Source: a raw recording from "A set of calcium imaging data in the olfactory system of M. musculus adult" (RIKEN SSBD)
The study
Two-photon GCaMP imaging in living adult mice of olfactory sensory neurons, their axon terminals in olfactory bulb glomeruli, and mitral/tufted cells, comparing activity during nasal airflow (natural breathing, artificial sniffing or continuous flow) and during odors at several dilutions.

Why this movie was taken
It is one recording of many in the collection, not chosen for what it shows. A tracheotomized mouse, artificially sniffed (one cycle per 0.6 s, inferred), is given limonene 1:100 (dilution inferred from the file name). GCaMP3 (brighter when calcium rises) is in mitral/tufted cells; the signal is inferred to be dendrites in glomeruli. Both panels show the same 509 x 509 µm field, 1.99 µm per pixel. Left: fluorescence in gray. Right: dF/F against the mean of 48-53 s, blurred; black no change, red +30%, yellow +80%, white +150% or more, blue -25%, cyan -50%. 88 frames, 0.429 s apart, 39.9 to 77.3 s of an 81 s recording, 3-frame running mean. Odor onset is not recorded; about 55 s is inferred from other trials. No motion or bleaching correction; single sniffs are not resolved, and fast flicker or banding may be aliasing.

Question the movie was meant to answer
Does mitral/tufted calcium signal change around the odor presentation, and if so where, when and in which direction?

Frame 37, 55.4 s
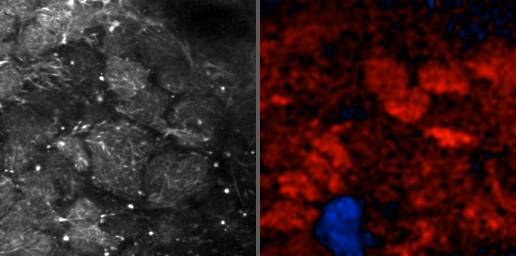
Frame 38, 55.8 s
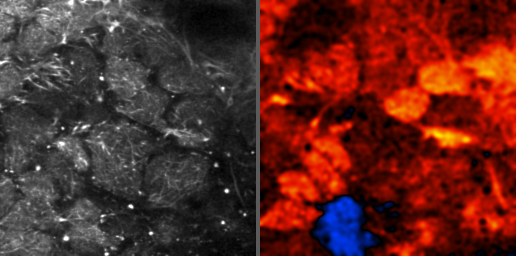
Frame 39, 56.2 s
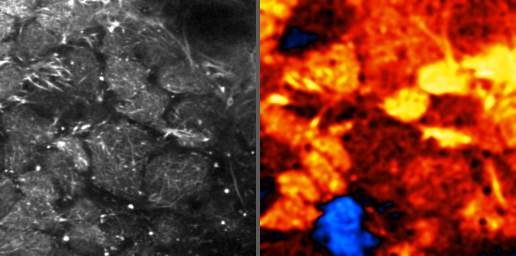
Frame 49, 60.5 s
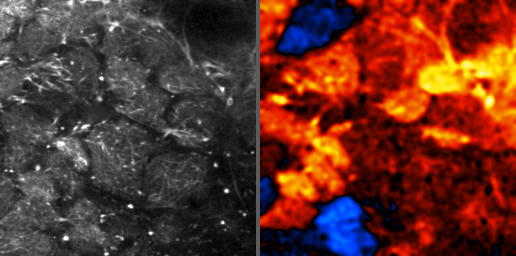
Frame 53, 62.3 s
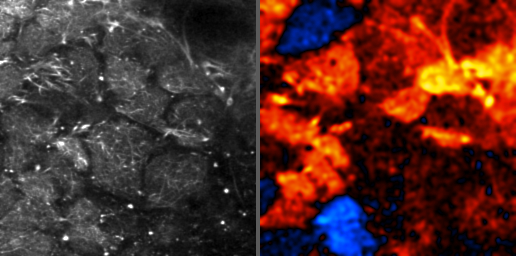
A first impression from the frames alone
Two suppressed glomeruli follow different clocks, and one deepens when the odor ends. Seen: the brightest tuft falls in the first response frame (55.4 s), reaches about 30% below rest, eases slowly, and is back near rest at 68.3 s. The upper-left glomerulus falls later (56.2 s), deepens through the odor, then drops further to about 40% below rest at 68.7 s, just as excitation collapses and the first tuft recovers. It then mostly recovers by 70.4 s. Known: tufts can lose calcium through reduced sensory input or through periglomerular or short-axon inhibition. Inference: a single bulb-wide inhibitory signal cannot give opposite offset behavior. The first tuft may lose sniff-driven input only while odor is present. The second may have inhibition partly offset by weak excitation, so that removing the odor unmasks it. The notes say the pattern repeats in a second limonene recording.

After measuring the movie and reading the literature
Odor's end briefly deepens one glomerulus's suppression
In two recordings of one patch of a mouse's smell center, limonene dimmed one spot only while the smell lasted, whereas another dimmed slowly and then dipped sharply for about two to three seconds as the smell apparently ended.

Not tested: the cause. There is no stimulus trace, airflow trace, glutamate or sensory signal, drug, inert marker or varied odor duration. Evidence is one field, apparently one mouse, two movies.

What is seen is clear. The lower-edge tuft drops at once to about -28%, holds, and is back near rest by 68.3 s. The upper-left region rises slightly, sinks to -16 to -19%, plunges to -43% at 68.7 s in both movies and recovers in two to three seconds. Its transient is 35-37% against a baseline null of 4%; the tuft's is within its null. The tuft's recovery and the upper-left fall coincide within what a 3-frame mean can resolve. Averaging cannot create such a trough, and drift is negligible.

The claim must be narrowed. Deepening is seen in one of the two regions suppressed in both movies; a third, passing threshold in one movie, does not deepen. The brief trough is also in two other counted regions, one of them excited by odor, so 3 of 12 show it, and one was placed after seeing the map. Upper left is patchy: its most suppressed part hardly deepens in the main movie. Light from excited neighbours may inflate the deepening: strong surround subtraction cuts it from 81 to 31 counts (main) and 92 to 40 (Limonene_7). The trough and its recovery survive.

Why does it happen? Suppression ending with the odor cannot fit upper left (test R2 about 0). Outlasting suppression fits (0.75-0.79), as the first reader's unmasking idea needs. But a separate offset pulse fits better (0.83-0.88), with one extra term. I hold the two equally likely. Either could arise in bulb interneurons or as a pause in sensory input. Processes that brighten at offset make an OFF circuit possible but do not identify it.

The tuft's 0.66 Hz ripple, the expected alias of the inferred sniff, falls from 2.2-2.4% to 0.6-0.9% in odor and returns; upper left keeps more. This agrees with lost sniff drive, but local inhibition would look the same. Opposite offsets do not exclude a shared inhibitory signal combined with different excitation.

The nearest opened paper, PMC8059884, has suppressed tufts with matching glutamate loss; PMC3578271 has OFF and inhibited juxtaglomerular cells. What remains new is the two suppression rules side by side, with the offset trough. The source paper was not reachable. I score it as a new case of a known kind.

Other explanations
1. Separate offset-triggered suppression (OFF circuit). For: fits best; OFF processes peak at 68.7-69.6 s; OFF juxtaglomerular cells exist (PMC3578271). Against: extra term; elements unidentified. About 40%, equal to unmasking.
2. Sensory after-suppression (adapted receptor neurons pause after odor). For: suppressed glutamate usually accompanies mitral/tufted suppression (PMC8059884). No measurement here separates it from bulb inhibition; it can underlie either version.
3. Out-of-focus light from excited neighbours masks suppression during odor. Partly supported: subtracting 0.6 of a surround ring changes upper left from -56 to -89 counts during odor and from -137 to -120 at the trough, so the deepening shrinks from 81 to 31 counts (main; 92 to 40 in Limonene_7). It stays in 2 of 2 movies, and the recovery to near rest remains. My earlier argument from a distant dark area was weak, since the adjacent corner loses about 200 counts at offset. Mixing may produce much of the measured deepening, but not the 2-3 s trough below the post-odor level, because the corner does not recover with it. About 10% as the main cause.
4. Two overlapping compartments in upper left. For: the gradient in a check. About 30%, compatible with the others.
5. Flow or pressure change at valve switching. No flow trace; about 10%, not excluded.
6. Motion, focus, bleaching: unlikely.
7. One bulb-wide inhibitory signal. Opposite offsets exclude it only if it acts alone and equally; shared inhibition plus different excitation is possible, so the first reader's exclusion is too strong.

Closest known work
Nearest: PMC8059884 (opened). Same: suppressed mitral/tufted tufts and diverse time courses under artificial inhalation, suppression usually matching reduced glutamate. Differs: passages read describe no deepening at odor offset.
PMC3578271 (opened): OFF and inhibited juxtaglomerular neurons, offset shown with varied odor duration. Differs: juxtaglomerular cells, and the OFF response is an increase.
PMC6397952 (opened): mitral/tufted subset signals concentration increments or decrements. Differs: spikes, concentration steps.
PMC11908152 (opened): excited and suppressed mitral/tufted glomeruli by concentration; no offset trough in passages read.
PMC13116878 (opened): airflow-dependent basal glomerular activity allowing graded decreases.
PMC4219419 (opened), PMC3610170 (opened): nothing equivalent in passages read. PMC4585128: not opened.
What is left as new: a short offset trough in one suppressed region beside a purely odor-locked suppression in another, in the same field. Papers were read in passages, and the search was short.

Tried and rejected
Drift, motion. Focus: median ratio of 122 puncta at the trough was 0.84, against my reading, but this set includes responsive neuropil; of the brightest listed, 40 of 48 stay within 10%; that they are inert is inferred. Extra suppressed zones in dark areas were an artefact of adding 10 counts to the denominator and vanish with F0>60. First linear fit: replaced as unfair. Processing: a 3-frame running mean has only positive weights, so it can blunt but not create a trough; it does blur timing to about a frame. The excerpt (39.9-77.3 s) omits early and late data; the baseline was fixed before odor, and bleaching is slow while the trough is not. Depth is a single optical plane, so light mixing across depth is possible.

